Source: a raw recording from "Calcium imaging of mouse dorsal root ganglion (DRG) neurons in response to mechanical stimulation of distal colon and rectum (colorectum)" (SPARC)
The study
Colorectum, spinal nerves and T12 to S1 DRGs are kept alive ex vivo, still connected, in 32–34°C Krebs solution. The colorectum is distended, sheared by fluid flow or given chemicals while one whole DRG is imaged, to find which neurons respond and where they lie.

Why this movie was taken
It is one of many recordings across ganglia, mice and stimuli, not chosen for what it shows. This is the L1 DRG of a female, 16.7 weeks, saline group. The stimulus, read from the file name, is probably graded colorectal distension (15 to 60 mmHg); onset times are not recorded. VGLUT2 sensory neurons express GCaMP6f (brighter when calcium rises); only a small share of a ganglion's neurons serve the colon. Top: widefield fluorescence, reduced in size. Bottom: same field, aligned, each spot's rise over its baseline relative to its surroundings (black none, white 4%), lightly smoothed in space and time; it hides field-wide changes, and focus shifts, movement or debris can light it up. Rings or crescents when tissue shifts are probably dust. 175 frames, one in 12 kept, 0 to about 35 s (timed from this mouse's other recordings); brief events can be missed. Scale unknown.

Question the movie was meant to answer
Do any neurons in this ganglion change their calcium signal during the recording, and if so which, when and for how long?

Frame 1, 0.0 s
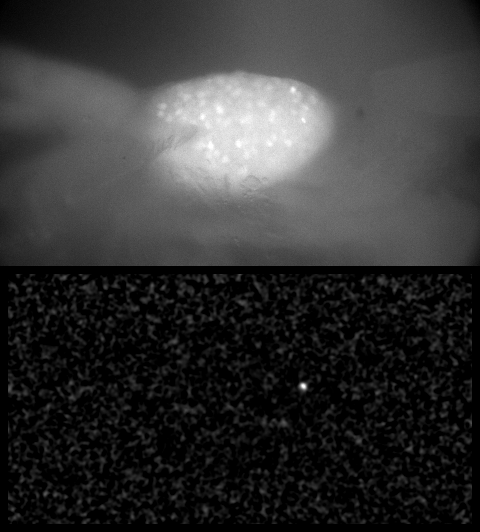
The L1 ganglion holds the cell bodies of sensory neurons whose axons split, one branch running to peripheral tissue and the other to the spinal cord. Most serve skin and muscle; a minority reach the colorectum, where stretch of the wall opens mechanically gated channels in their endings. Resulting spikes travel up the nerve and also invade the soma, where voltage-gated calcium channels open and calcium binds GCaMP6f. A brighter soma therefore reports recent firing, outlasting the spikes because calcium must be cleared and the sensor must release it. Probable graded distension will test which neurons respond.

Many VGLUT2-lineage somata stand out at rest as round spots within the oval ganglion, over haze from deeper, out-of-focus cells. Their standing brightness reflects sensor expression and depth as well as calcium, so bright does not mean active. Only one cell, a small, bright soma toward the ganglion's far end, away from the frayed connective tissue, is strongly above its own baseline; its compact shape and match to a visible cell favour a real calcium rise over tissue movement. Since it is already raised at the first frame, its onset is unseen: it may be firing spontaneously, or the stimulus may already have begun. A much weaker, soma-sized rise lies in the lower part of the same end, where no sharp cell is visible. A few spikes in a deep neuron could cause it, but one moment cannot settle that.

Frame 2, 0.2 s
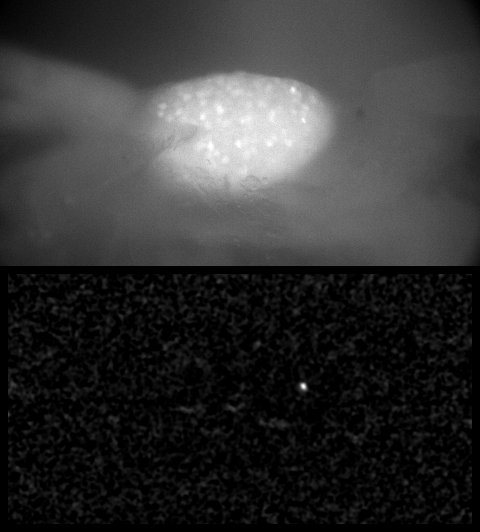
The same small soma near the ganglion's far end keeps its calcium above baseline, and no other neuron has joined it. A persistent signal confined to one cell body fits a neuron that fired shortly before or is still firing. In sensory neuron somata, calcium entering with spikes is typically pumped out and buffered over hundreds of milliseconds to seconds, so 0.2 s is too short to tell ongoing firing from slow clearance, especially with the map smoothed in time. The weaker rise in the lower part of that end is already fading, as it would after only a few spikes.

A few faint, flattened streaks across the middle of the ganglion are barely above the background flicker and do not have the round outline of a soma, so a slight tissue shift is more likely than new firing. There is still no sign of a group of neurons being recruited together, as a distension step might do, though a weak response could be missed.

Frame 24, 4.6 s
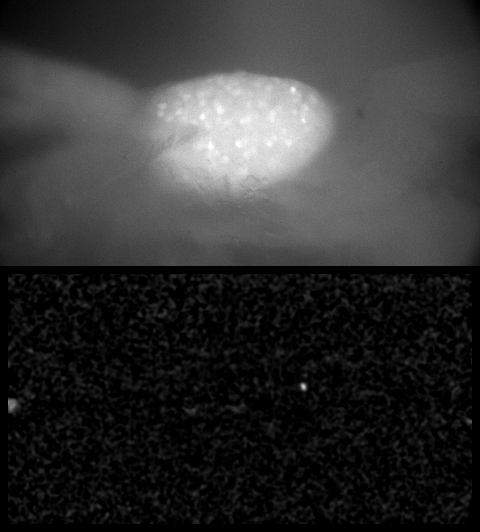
The single raised soma still holds its calcium above baseline more than 4 s on, but the rise looks somewhat weaker, and the cell itself is less bright in the ganglion. One short burst before the recording would probably have largely cleared by now, because GCaMP6f itself releases calcium within about a second. Continued low-rate firing that is tapering off, or unusually slow pumping and release from mitochondria, would fit better. A stressed cell with leaky calcium handling could look the same, and with no onset seen, this cannot yet be tied to distension.

No other neuron has joined it. The faint streaks across the middle of the ganglion come and go without growing into soma-shaped signals, which supports slight tissue movement. A patch at the field border flickers too, but it lies well outside the ganglion, where no cell bodies are visible, so it is probably an edge or motion effect. Either the distension has not started, or few L1 neurons here respond to it detectably.

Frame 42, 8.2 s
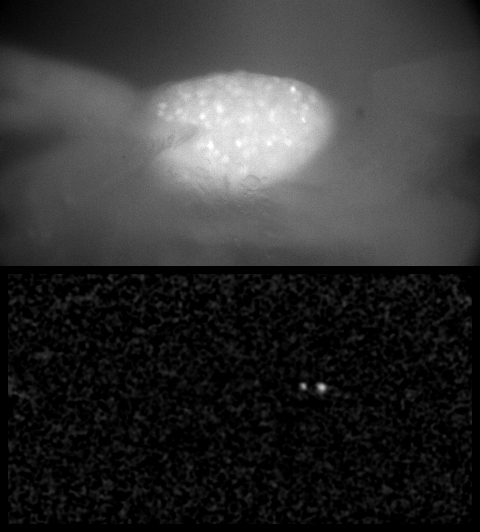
A second sensory neuron has begun to fire, probably in a sustained train. It lies next to the already raised soma, nearer the ganglion's far edge, and its calcium is distinct by 6.4 s, then climbs to exceed its neighbour's by 8.2 s. In DRG somata of this mouse line, single spikes give brief GCaMP6f transients that fade in 1 to 2 s and add up when spikes come faster than about one every 2 s (PMC6513768), so a climb of over a second suggests calcium entering with successive spikes faster than pumps clear it. The cell hardly stands out at rest, so it was probably dim or deep; its round, growing signal argues against tissue shift.

A third neuron, over a visible soma beside the first, rises from about 6.8 s, peaks at 7.4 s and is nearly back by 8.2 s, consistent with a brief burst. Weaker, sub-second rises at 5.3 and 6.9 s in the lower part of this end fall where a faint rise was seen at 0.0 s, so a deep neuron is probably firing a few spikes at a time. The first neuron keeps declining slowly. This staggered onset could mark distension recruiting afferents with different thresholds, but coincidental spontaneous firing is not excluded.

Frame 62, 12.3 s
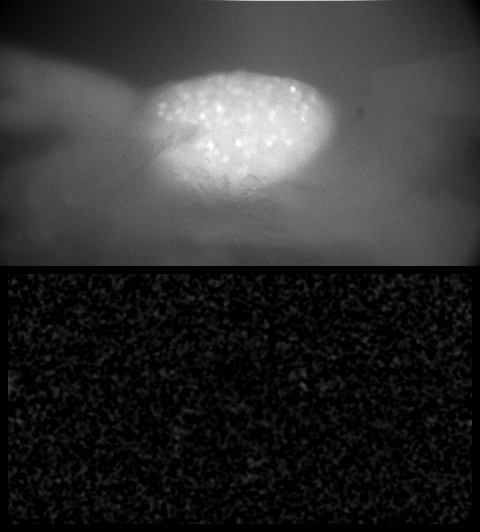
Both active neurons near the ganglion's far edge are returning toward resting calcium, probably because their firing has slowed or stopped and pumps and mitochondria are clearing what entered. The later-recruited cell peaks at about 8.2 to 8.9 s, weakens over roughly two seconds and is nearly lost by 11.7 s, so its response lasted about 5 s. That decline is slower than GCaMP6f's own release of calcium, favouring tapering spikes or slow clearance. The first cell, raised since the start, outlasts it slightly and is barely detectable at 12.3 s.

The deep neuron in the lower part of this end probably fires again: a soma-sized rise lasts from about 9.5 to 9.9 s, in the same place as its rises at 0.0, 5.3 and 6.9 s. Return to one spot makes noise unlikely and points to one cell firing brief, recurrent bursts. Another site, a little way in from the first soma, is raised once from about 10.1 to 11.1 s; no sharp cell lies there, so it could be a single burst in another deep neuron.

Afferent adaptation or a falling stimulus could explain the decline of the two neighbours. A bright edge enters the field slowly, but the dust shows no displacement and the tissue stays aligned, so movement is unlikely to account for it.

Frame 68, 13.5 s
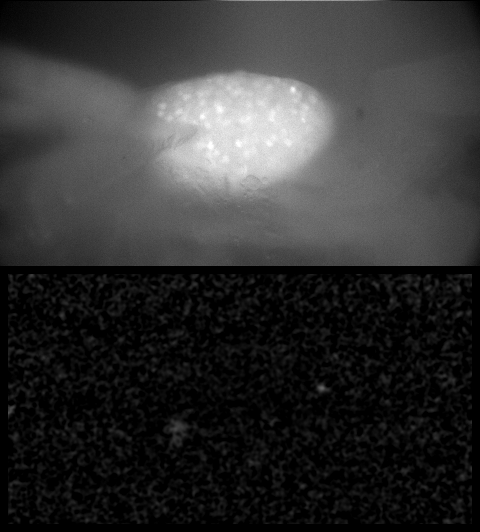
The later-recruited neuron at the ganglion's far edge has probably fired again. Its calcium had almost returned to rest, but a compact signal at what appears to be the same place emerges at about 12.7 s and strengthens to 13.5 s. A second rise so soon suggests the cell was repolarised and still excitable, firing in bouts rather than in one adapting train. A new pressure step could do this, as could irregular spontaneous firing. Its neighbour, active from the start, no longer stands out.

A second signal grows from about 12.7 s near the frayed connective tissue, is clearest at 13.1 to 13.3 s, then becomes weaker and less regular. It is several soma-widths across and matches no sharp cell body, so it may be light spread from a deep, out-of-focus neuron. Shifting of the loose tissue there is an equally plausible cause, so I would not count it as a responder yet.

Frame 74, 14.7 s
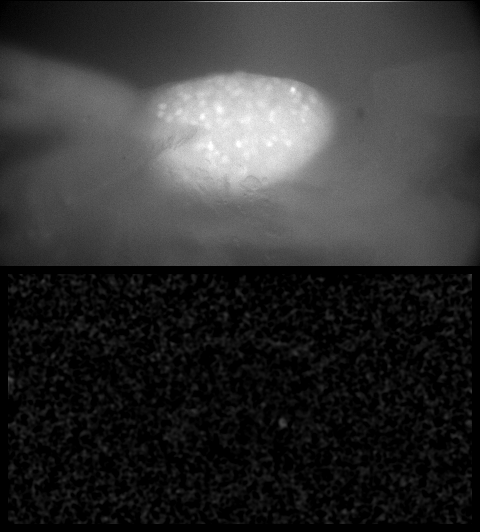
The deep neuron in the lower part of the far end has probably fired another short burst as the previous signals clear. A compact, soma-sized rise appears at 14.5 s and persists at 14.7 s, in the place that rose briefly at 0.0, 5.3, 6.9 and 9.7 s. No distinct cell body is visible there at rest, so the neuron is probably dim or deep. Earlier bursts faded in well under a second, so each probably held only one or a few spikes, with time for pumps to clear the calcium before the next.

The far-edge neuron's second bout fades from about 13.9 s and is essentially lost by 14.5 s. It lasted about 2 s, shorter than its first response, so probably fewer spikes loaded less calcium.

The broad signal near the frayed tissue holds until about 13.9 s, then fades in place by 14.5 s. That smooth time course makes a deep, defocused neuron more plausible, but tissue shift remains possible. Activity at different sites is brief and staggered, without group recruitment.

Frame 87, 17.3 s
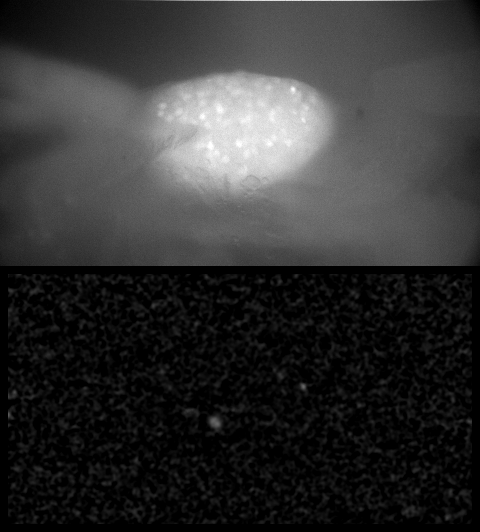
Two sensory neurons at separate sites are now loading calcium, so each is probably firing a train. A small soma toward the far end rises faintly at about 15.7 s and stays raised through 17.3 s. It is the same sharp, visible cell that was active at the start, so this neuron fires in recurrent bouts. A new neuron near the frayed tissue is absent at 16.5 s, distinct at 16.7 s and stronger at 17.3 s. Its compact, round signal lies over or beside a visible cell body, and its steep rise suggests spikes admitting calcium faster than pumps remove it.

The deep neuron that rose at 14.5 s is lost by about 15.1 s, so it again gave only a brief burst. A faint rise at 15.1 to 15.5 s falls on the soma beside the first cell that was briefly active near 7.4 s; it is close to the detection limit. A flattened patch beside the new cell may be tissue movement. The two clear onsets differ by about a second, which could reflect a distension step reaching different thresholds, but two cells could also coincide by chance.

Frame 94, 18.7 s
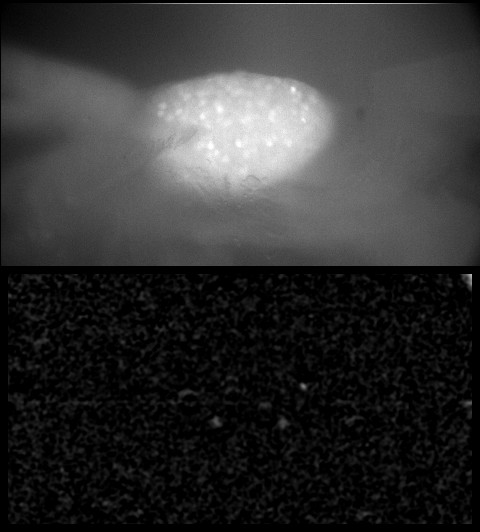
A third sensory neuron has joined the two already active, while the one near the frayed tissue is past its peak. The third signal is faint at 17.5 to 17.7 s, lost at 18.1 to 18.3 s, then returns at 18.5 s and is clearer by 18.7 s. It lies exactly where brief rises came at 0.0, 5.3, 6.9, 9.7 and 14.5 s, so the same deep neuron in the lower part of the far end is probably firing two more short bursts. Repeats this short and irregular fit recurrent spontaneous firing better than a response to a held pressure; in a shear-flow recording of the same ganglion this site also flashes repeatedly.

The neuron near the frayed tissue holds its peak to about 17.7 s, then weakens but stays raised at 18.7 s. That partial fall fits slowing spikes, with pumps outpacing calcium entry. The small far-end soma stays raised, now for about 3 s, favouring continued firing over one burst.

The preparation shifts at 18.7 s, producing arcs and streaks that are not cells. All three signals began before it, so the shift did not create them, and whatever moved the tissue did not start this activity.

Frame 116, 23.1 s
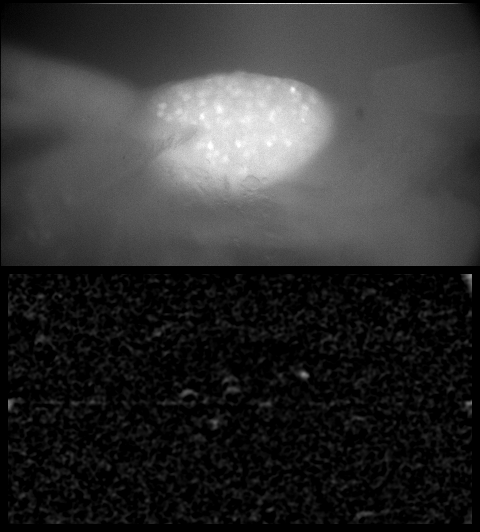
A different sensory neuron toward the ganglion's far end has begun to fire as its small neighbour quietens. The small soma active at 18.7 s fades gradually to just above baseline by about 20.3 s, swells faintly at 20.7 to 21.9 s, then is lost. At 21.1 to 21.3 s calcium rises at a separate site, over a visible cell body a short distance away, and strengthens to 23.1 s. A rise lasting over a second fits a train of spikes more than a single burst. It is not either of the early pair: it lies where the third, brief signal appeared near 7.4 s, so this cell was active before.

The neuron near the frayed tissue is lost at 19.5 s, then returns at about 20.1 to 21.3 s and again from 22.3 s, peaking near 22.7 s almost as high as at first, which is consistent with intermittent bouts of firing. The deep lower neuron falls quiet by 19.5 s and does not return.

The persistent arcs mid-ganglion are probably dust displaced by the shift that began at 18.7 s. The earlier signals fell at different speeds after it, and two came back while the tissue was still displaced, so lost focus is not the whole explanation. Handover between neighbours argues against one uniform, sustained drive.

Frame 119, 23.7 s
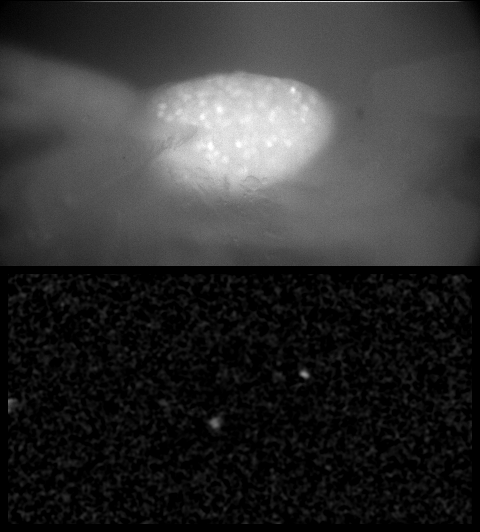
Two sensory neurons are now clearly loaded with calcium at once, so both are probably still firing. The neuron toward the far end strengthens to about 23.3 to 23.5 s, then eases slightly by 23.7 s. It has been raised for over 2 s, and the levelling suggests that calcium entry with each spike is now roughly matched by pumping. The neuron near the frayed tissue dips at 23.1 s and recovers by 23.7 s, consistent with another bout of spikes.

The mid-ganglion arcs vanish by 23.5 s as the preparation shifts back, about 4.8 s after it moved. Published work with a similar preparation used 5 s pressure steps (PMC6513768), and another probable distension recording of this ganglion shows a shift like this while its shear-flow recordings do not, so the displacement was probably the colon tugging on the nerves during a step. If so, neither cell followed the step: the far-end neuron started more than 2 s into it, the other was active before it, and both signals persist after its release. Overlapping activity in separate cells is therefore only weakly linked to pressure, and no wider group joins.

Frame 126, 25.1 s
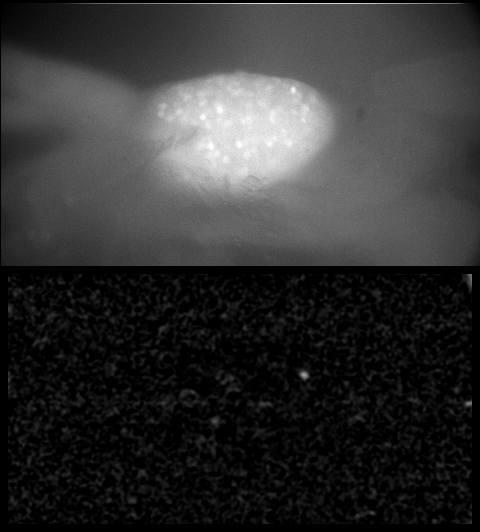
The two active neurons now part ways: the far-end cell probably keeps firing while the one near the frayed tissue slows. The far-end soma stays clearly raised throughout, about 3.8 s after its rise began, and looks no weaker at 25.1 s than at 23.7 s. Single-spike transients in DRG somata usually fade in 1 to 2 s (PMC6513768), so repeated spikes probably keep replacing the calcium that is pumped out, although slow clearance could contribute.

The neuron near the frayed tissue begins to weaken at about 24.1 s, is dim by 24.5 s and lingers faintly to 25.1 s. A faint ring, probably dust displaced by tissue shift, appears only at 25.1 s, so this decline is more likely real calcium clearance. The tissue sat at its undisplaced position for most of this interval, so if displacement marks pressure, the far-end cell fires on between steps. That fits spontaneous firing, or an afterdischarge, better than an afferent held active by stretch, and no other neuron joins.

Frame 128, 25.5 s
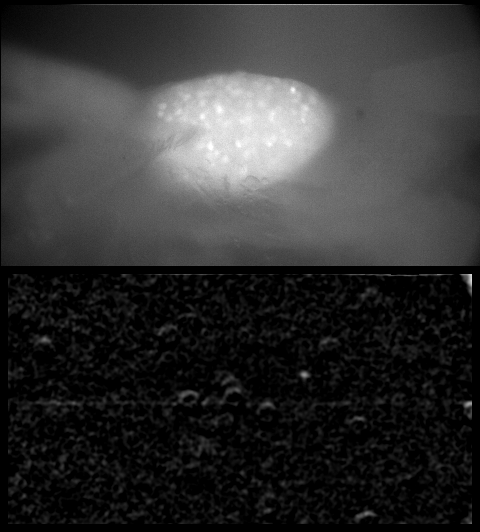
The far-end neuron still holds raised calcium, now over 4 s after its rise began, so firing probably continues, though slow clearance could contribute. It looks slightly dimmer and flatter at 25.5 s, but this small change comes as the preparation shifts, so it does not yet show that spiking is slowing. The neuron near the frayed tissue is only faint at 25.3 s and close to lost by 25.5 s. Most of its decline preceded the strong movement, which fits pumps finishing the removal of calcium after firing slowed or stopped, but displacement may have hidden the last trace.

No new neuron has joined. The crescents that strengthen together share one orientation and also lie well outside the ganglion, where no cell bodies are visible, so they report a shift against dust rather than recruitment. This is the second such shift: it starts 1.6 s after the first ended and is larger. Growing shifts at this spacing also occur in another probable distension recording of this ganglion and are absent under shear flow, so it probably marks the next, stronger pressure step tugging on the attached nerves. That dating is inferred, not recorded, but at its onset no silent neuron is visibly recruited.

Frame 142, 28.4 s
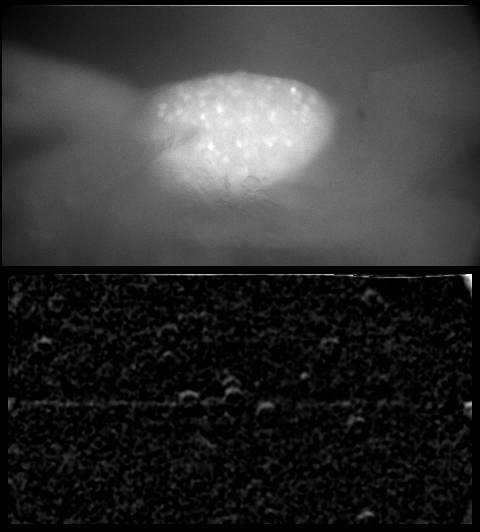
The far-end neuron has probably paused, or nearly so, after its longest bout so far. Its calcium stays high to 27.4 s and is strongest around 26.6 to 27.0 s, so the earlier dimming was not the start of a decline. The soma then fades sharply to about a third of its peak by 28.2 s, roughly 7 s after its rise began, and is slightly brighter again at 28.4 s. The dust crescents hardly change across that drop, so movement is unlikely to explain it.

The speed of the fall is informative: this cell can clear most of its calcium within roughly a second, which makes slow clearance a weaker explanation for the long plateau and continued spiking a stronger one. The tissue also stays displaced throughout, so if displacement marks a pressure step, firing fell while the colon was still distended. That does not suit a slowly adapting stretch afferent stopping on release; adaptation or an irregular spontaneous train fits better. The neuron near the frayed tissue stays near baseline, and no convincing new cell joins.

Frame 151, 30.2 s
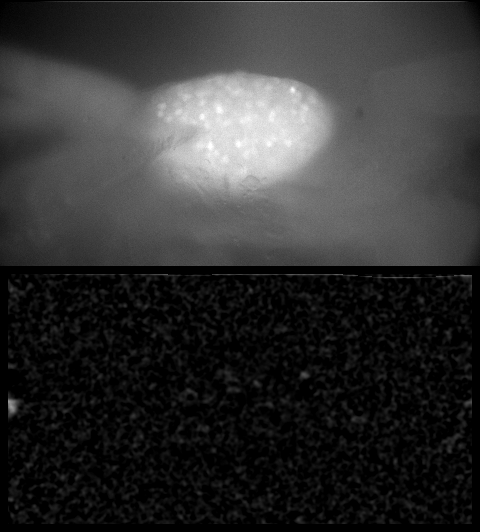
The far-end neuron has probably fired again, so the sharp fall before 28.4 s was a pause rather than the end of its activity. Its soma is still weak at 28.4 s, brightens through 29.0 s, is clearest at about 29.2 to 29.4 s and weakens by 29.6 to 29.8 s, with roughly half the rise left at 30.2 s. This rise is smaller and shorter than the long plateau, consistent with fewer spikes admitting less calcium, part of which pumps remove within about a second.

The dust crescents stay fairly steady through that rise and fall, so movement is unlikely to have made it. They nearly vanish by 30.2 s as the preparation shifts back after about 5.1 s, close to the 5 s pressure steps used in published work with a similar preparation (PMC6513768), so this probably marks release. The neuron's pause, renewed firing and fading all fell within one displacement, which points to irregular firing not set by the pressure's start or end. No other neuron convincingly joins, and the one near the frayed tissue stays quiet even after the tissue resettles.

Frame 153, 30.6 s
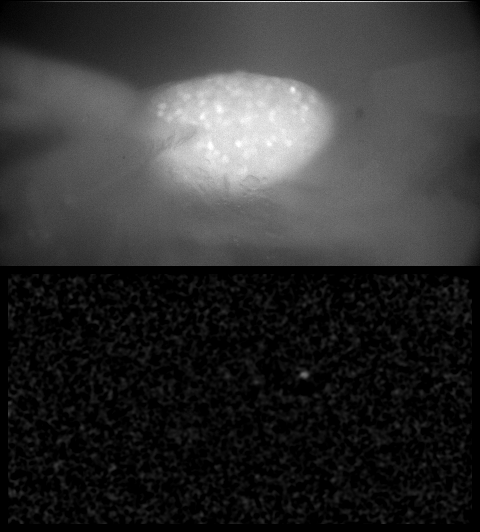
The far-end neuron has probably fired again before its calcium returned fully to rest. The trace left at 30.2 s strengthens at 30.4 s and is a distinct, compact signal by 30.6 s, over a visible small soma. Pumps can only lower the calcium left by the previous bout, so this renewed rise calls for fresh entry, most simply through voltage-gated channels opened by new spikes. It began within about a second of the last peak, so this cell seems to fire in closely spaced bouts, though so far this rise is too short to tell a brief burst from a new train.

The dust crescents are essentially gone throughout and the patch at the field border fades as the soma brightens, so tissue shift is an unlikely cause. No other neuron convincingly joins. Renewed firing in one cell just after the tissue has returned favours irregular spontaneous activity over a stretch response, although an afterdischarge or residual stretch is not excluded.

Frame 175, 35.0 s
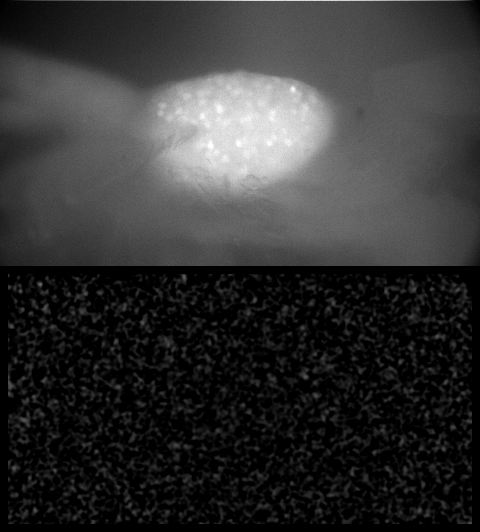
The far-end neuron ends its last clear bout and goes quiet, probably because spiking stopped and pumps brought its calcium back to rest. Its soma is brightest at 31.4 s, weaker at 32.0 s and lost by 32.8 s, so this bout lasted roughly 2 s, longer than a single brief burst but well short of the long plateau. The dust crescents do not return as it fades, which favours real clearance over movement. The cell then stays near baseline until the very last frame, where a faint rise reappears at its site; one noisy moment cannot show whether it has fired again.

No other neuron convincingly joins. The coarser flicker at 35.0 s covers the whole field, probably because smoothing has fewer frames to average there, and could hide a weak response.

Overall, about five neurons changed their calcium, in staggered bouts from under a second to about 12 s, most of them recurring. None clearly followed the two tissue displacements that probably mark the strongest pressure steps, and this last bout began after the second had ended. Spontaneous firing fits best, so none can be called a colonic afferent.

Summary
DRG neurons carry signals from peripheral tissue to the spinal cord. Spikes invading the soma open calcium channels, calcium binds GCaMP6f, and pumps and mitochondria then clear it, so a brighter soma reports recent firing. In this L1 ganglion most visible neurons stayed at baseline, while about five were active at staggered times. One small soma toward the far end was raised at 0 s, declined until about 12 s and was raised again from 15.7 to about 21.9 s. A dim far-edge neighbour rose from 6.4 to 11.7 s and from 12.7 to 14.5 s. A third far-end soma rose briefly near 7.4 s, held a long bout from about 21.2 to 28 s, and fired again around 29.3 s and from 30.4 to 32.4 s. A deep neuron lower at that end gave sub-second bursts near 0.0, 5.3, 6.9, 9.7, 14.6, 17.6 and 18.8 s. A neuron near the frayed tissue was active, with gaps, from 16.7 to about 25.3 s.

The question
Yes: probably five neurons changed their calcium, for under a second to about 12 s, and four recurred. The far-end cells are clear; the deep neuron is weak, but its rises return to one spot. A single rise at 10.1 to 11.1 s and a broad one near 13 s remain uncertain. Stimulus times were not recorded, but the preparation was displaced from 18.7 to 23.5 s and, further, from 25.1 to 30.2 s. Another probable distension recording of this ganglion shows the same pattern, its shear recordings do not, and published steps last 5 s (PMC6513768), so these probably mark the two strongest pressures. No neuron starts and stops with them. Three of the five sites (far-edge, third and deep) also rise in a shear recording of the same ganglion, so much of this activity is probably spontaneous. Earlier, weaker steps cannot be dated from the movie.

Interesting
1. The deep neuron burst about seven times in 19 s, then fell silent for the remaining 16 s, from about when the larger displacements began. Distension might have suppressed it, or the pause may be chance; under shear it bursts throughout. Low confidence. Test: repeat the pressure steps with recorded timing and compare burst rates before, during and after.

2. Close neighbours at the far end behaved differently: one declined over about 12 s, the other lost most of its calcium within about a second near 28 s, then resumed. Firing may have tapered in one and paused in the other, or their pumps and mitochondria may differ. Moderately sure of the difference, not its cause. Test: drive both with identical nerve shocks and compare decays.

3. Most active cells lie toward the far end and partly take turns. Shared targets are possible, or chance among few cells. Coupling seems less likely: dye passed from neurons to neighbours' satellite glia in no 3-month-old mice and in few 8-month or older ones, and never directly between neurons (PMC9916822). Low confidence. Test: map active sites across recordings against shuffled positions, and block gap junctions.

